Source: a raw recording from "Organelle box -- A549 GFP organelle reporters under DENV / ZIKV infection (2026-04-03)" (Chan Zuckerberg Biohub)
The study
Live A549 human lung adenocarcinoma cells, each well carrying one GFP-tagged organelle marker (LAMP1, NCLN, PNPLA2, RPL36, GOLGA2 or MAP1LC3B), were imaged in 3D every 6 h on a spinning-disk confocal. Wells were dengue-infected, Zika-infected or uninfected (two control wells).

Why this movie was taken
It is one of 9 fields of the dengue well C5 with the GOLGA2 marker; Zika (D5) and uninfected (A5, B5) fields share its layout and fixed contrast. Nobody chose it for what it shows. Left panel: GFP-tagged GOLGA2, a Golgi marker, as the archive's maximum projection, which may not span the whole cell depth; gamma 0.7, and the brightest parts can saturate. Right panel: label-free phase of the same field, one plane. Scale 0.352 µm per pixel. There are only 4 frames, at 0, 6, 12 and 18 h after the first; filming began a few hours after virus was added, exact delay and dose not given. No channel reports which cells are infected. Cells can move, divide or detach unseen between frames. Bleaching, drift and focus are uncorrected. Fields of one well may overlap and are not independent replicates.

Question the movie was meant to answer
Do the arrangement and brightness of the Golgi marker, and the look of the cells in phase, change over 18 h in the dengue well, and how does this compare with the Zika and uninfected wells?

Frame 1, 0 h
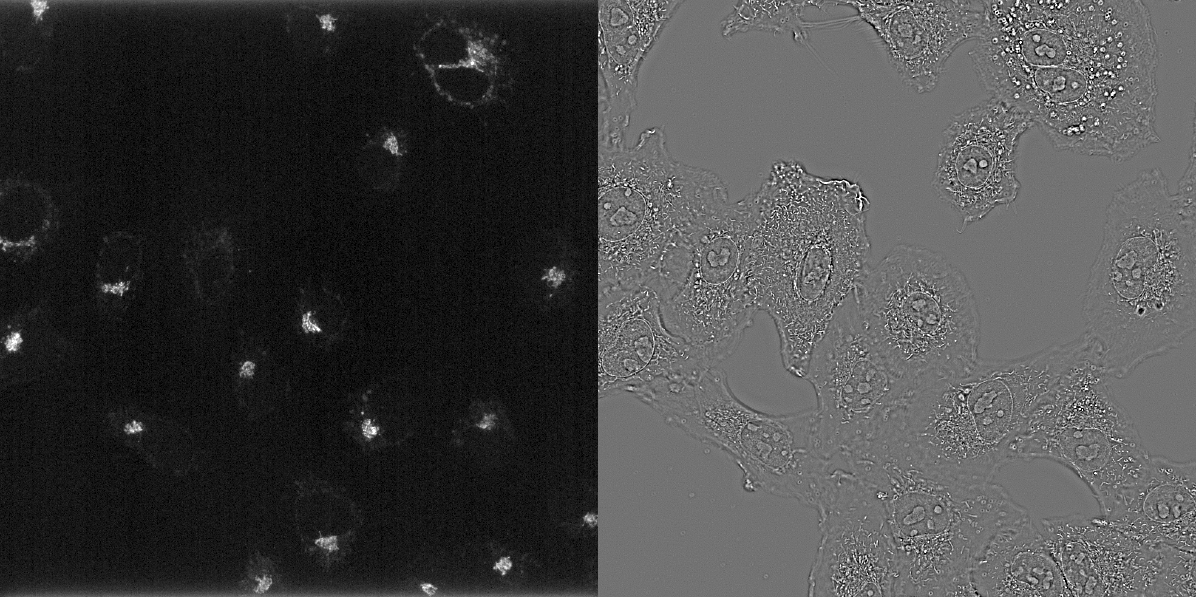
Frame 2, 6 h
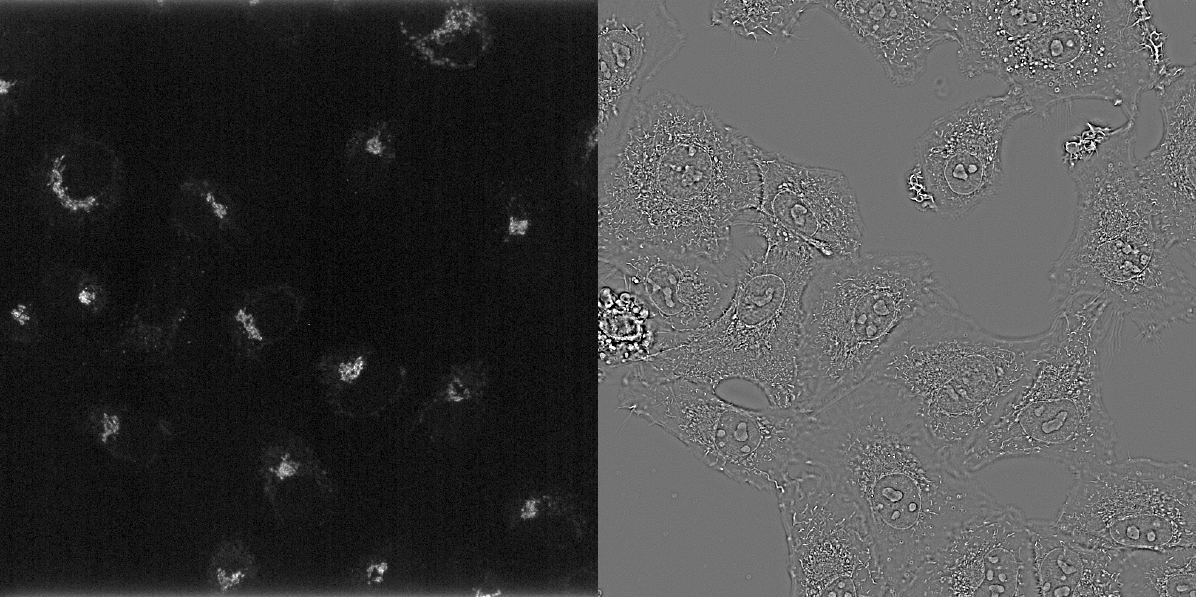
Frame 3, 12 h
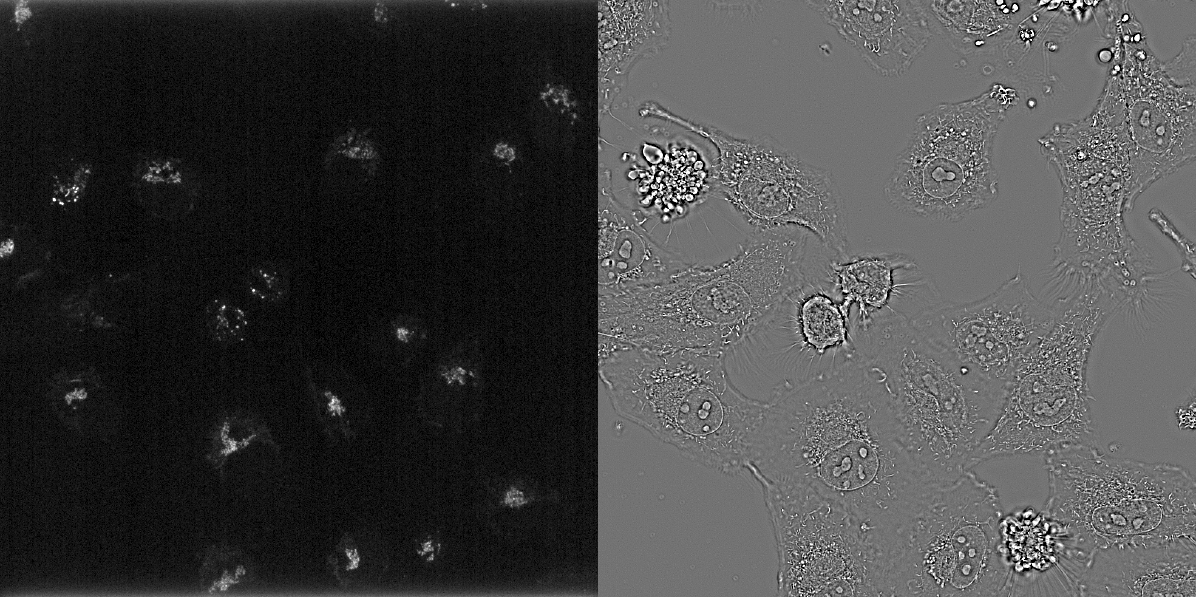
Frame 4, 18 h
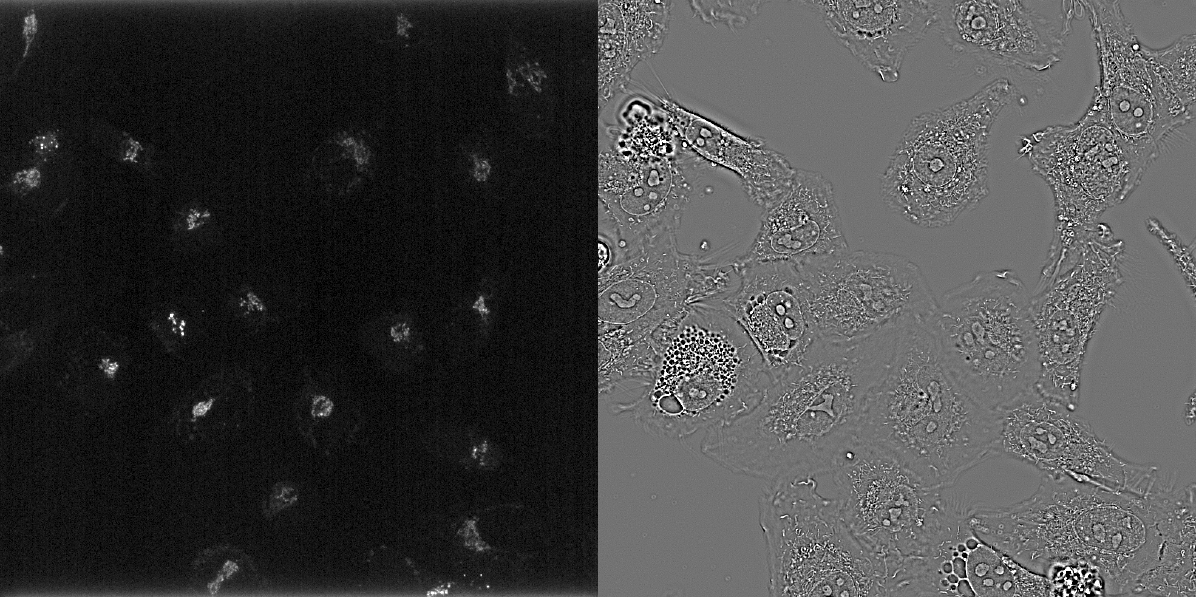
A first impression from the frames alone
Possible sister-cell divergence after division: one Golgi regathers, the other stays in bright clumps as vacuoles form. Frames: two small, partly rounded cells lie side by side at 12 h with scattered GOLGA2 puncta. At 18 h, near this site, one flat cell has a loose juxtanuclear cluster and one small cell has vacuoles and several separate bright clumps. Established: the mitotic Golgi normally reassembles early after division. Inference: if these are the sisters, one failed or delayed ribbon repair, perhaps through stress or unequal inheritance of damage or virus. Lineage was not tracked.

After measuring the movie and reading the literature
Two likely sister cells differ after dividing
In a dengue-exposed well, a cell caught just after dividing probably gave one flat, normal-looking daughter and one shrunken daughter whose Golgi had also gathered but lay in a few bright clumps; with a single pair, neither their sisterhood nor a failure of Golgi repair is shown.

What is missing comes first. Frames are 6 h apart, nothing marks infected cells, and there is one pair, so sisterhood, infection and cause cannot be tested here.

When a human cell divides, its Golgi breaks up, is shared out, and reforms in each daughter (review). The first reader suggested that one daughter did so here and its sister failed.

The division itself is convincing. At 12 h two rounded cells with retraction fibres meet at a narrow neck, with scattered GOLGA2 puncta. At 18 h a flat cell and a contracted cell with dark pockets lie near the site. Shortest-movement matching picks these two, but alternatives, including a different neighbour, cost only 9% more. Sisterhood is probable, not shown.

The claimed failure is weaker than described. Both Golgis, 2 of 2, regathered: Rg is 2.78 µm in the contracted cell and 2.53 in the flat one, against a frame median of 2.53. What remains is that the contracted cell's Golgi is brighter, partly saturated, and split into three or four clumps at 7 of 7 thresholds. A thicker cell in a maximum projection could account for the brightness, and links between clumps may lie outside the projected depth. The most vacuolated neighbour has one compact Golgi, so vacuoles and clumping do not simply go together.

Only one uninfected pair could be followed; both its Golgis were compact 6 h later. That favours a real difference but cannot set a rate. The Zika pair is in the last frame.

Broken-up Golgis looked commoner in two dengue fields at 12-18 h (11 of 82 vs 2 of 136 in three uninfected fields). Inspecting each counted object weakened this: without the pair, the case and rounded or blebbing cells, it is 4 of 75 vs 0 of 134 (p = 0.016), or 10 of 75 vs 2 of 133 at a stricter setting; counting only the 2 flat cells at the first setting it is not significant (p = 0.13). Golgi spread also differed slightly at 0 h. With one dengue well and fields that may overlap, these p values are descriptive.

The nearest opened paper reports GM-130 expansion in dengue- and Zika-infected cells of other lines. No paper comes with the dataset, and no search found sister-cell Golgi divergence under flavivirus. Only that contrast would be new, with n = 1. I commit, at about 50%, to an ordinary division with one probable daughter stressed; the stress being viral is inference. Minutes-scale tracking of many infected and control pairs with antigen staining would decide.

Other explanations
1. The 18 h cells are not both from this pair (about 25%). For: 6 h gap, 18 µm movement, near-tied assignments. Against: best match under both distance costs.

2. Delayed or failed ribbon relinking in one sister, perhaps from unequal inheritance (about 8%). For: clumps persist at 7 of 7 thresholds; the 1 uninfected pair is fully compact 6 h later (Rg 2.07 and 2.13 µm, largest piece 100%). Against: normal Rg; some dengue-field cells have clumped Golgis with no visible division (4 of 75); time since division unknown.

3. Shape and projection (about 10%): a thicker, contracted cell projects a brighter, saturated Golgi, and the maximum projection may miss links between clumps. For: 15 saturated pixels; threshold dependence of the flat cell. Against: clumps stay separate with scaled thresholds, but this cannot exclude links outside the projected depth.

4. Normal early-G1 asynchrony without virus (about 7%): not excluded by 1 uninfected pair.

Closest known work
Nearest opened: PMC8648732 (passages): flavivirus infection induces a Golgi stress response, with expanded or diffuse GM-130 (= GOLGA2) in dengue- and Zika-infected BHK-21, Vero and mosquito cells. Same: virus and marker. Differs: expansion and not a few clumps; no division or sisters in the passages read; other cells. Left as new: only the post-division sister contrast, n = 1.
PMC9263219 (opened, passages): review of the Golgi ribbon in division; equivalent pools go to daughters and reform rapidly at mitotic exit. Same: predicts both regather. Differs: no infection.
PMC9555206 (not opened, abstract): Zika-induced vacuoles, a signature of paraptosis, in neural progenitors. Differs: virus, cell type, no sisters.
PMC12322191 (not opened, abstract): unequal mitochondria and sister fate in C. elegans. Differs: organelle, programmed asymmetry.
PMC6299096 (not opened, abstract): similar sister fates in a cisplatin-treated colon cancer line. Differs: no virus; speaks mildly against divergence being common.
No paper found on sister-cell Golgi divergence under flavivirus.

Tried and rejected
Local phase standard deviation failed to separate wells; small dark blobs were used instead, and are contaminated by debris. Fixed GFP thresholds overstated fragmentation in dim cells (DENV_8 at 18 h: median largest piece 0.64 fixed vs 0.98 and 0.95 scaled). The first fragmentation count included the pair, the case itself and rounded or blebbing cells; it was inspected and recounted, which weakened it. Distance tracking was not decisive. Vacuolation as the cause of Golgi clumping was not supported by the most vacuolated neighbour. The rounded cell in uninfected2_1 at 12 h could not be matched to daughters. Drift was not measured separately; two cells moved only about 1 µm from 12 to 18 h in the assignment, against a large shift.

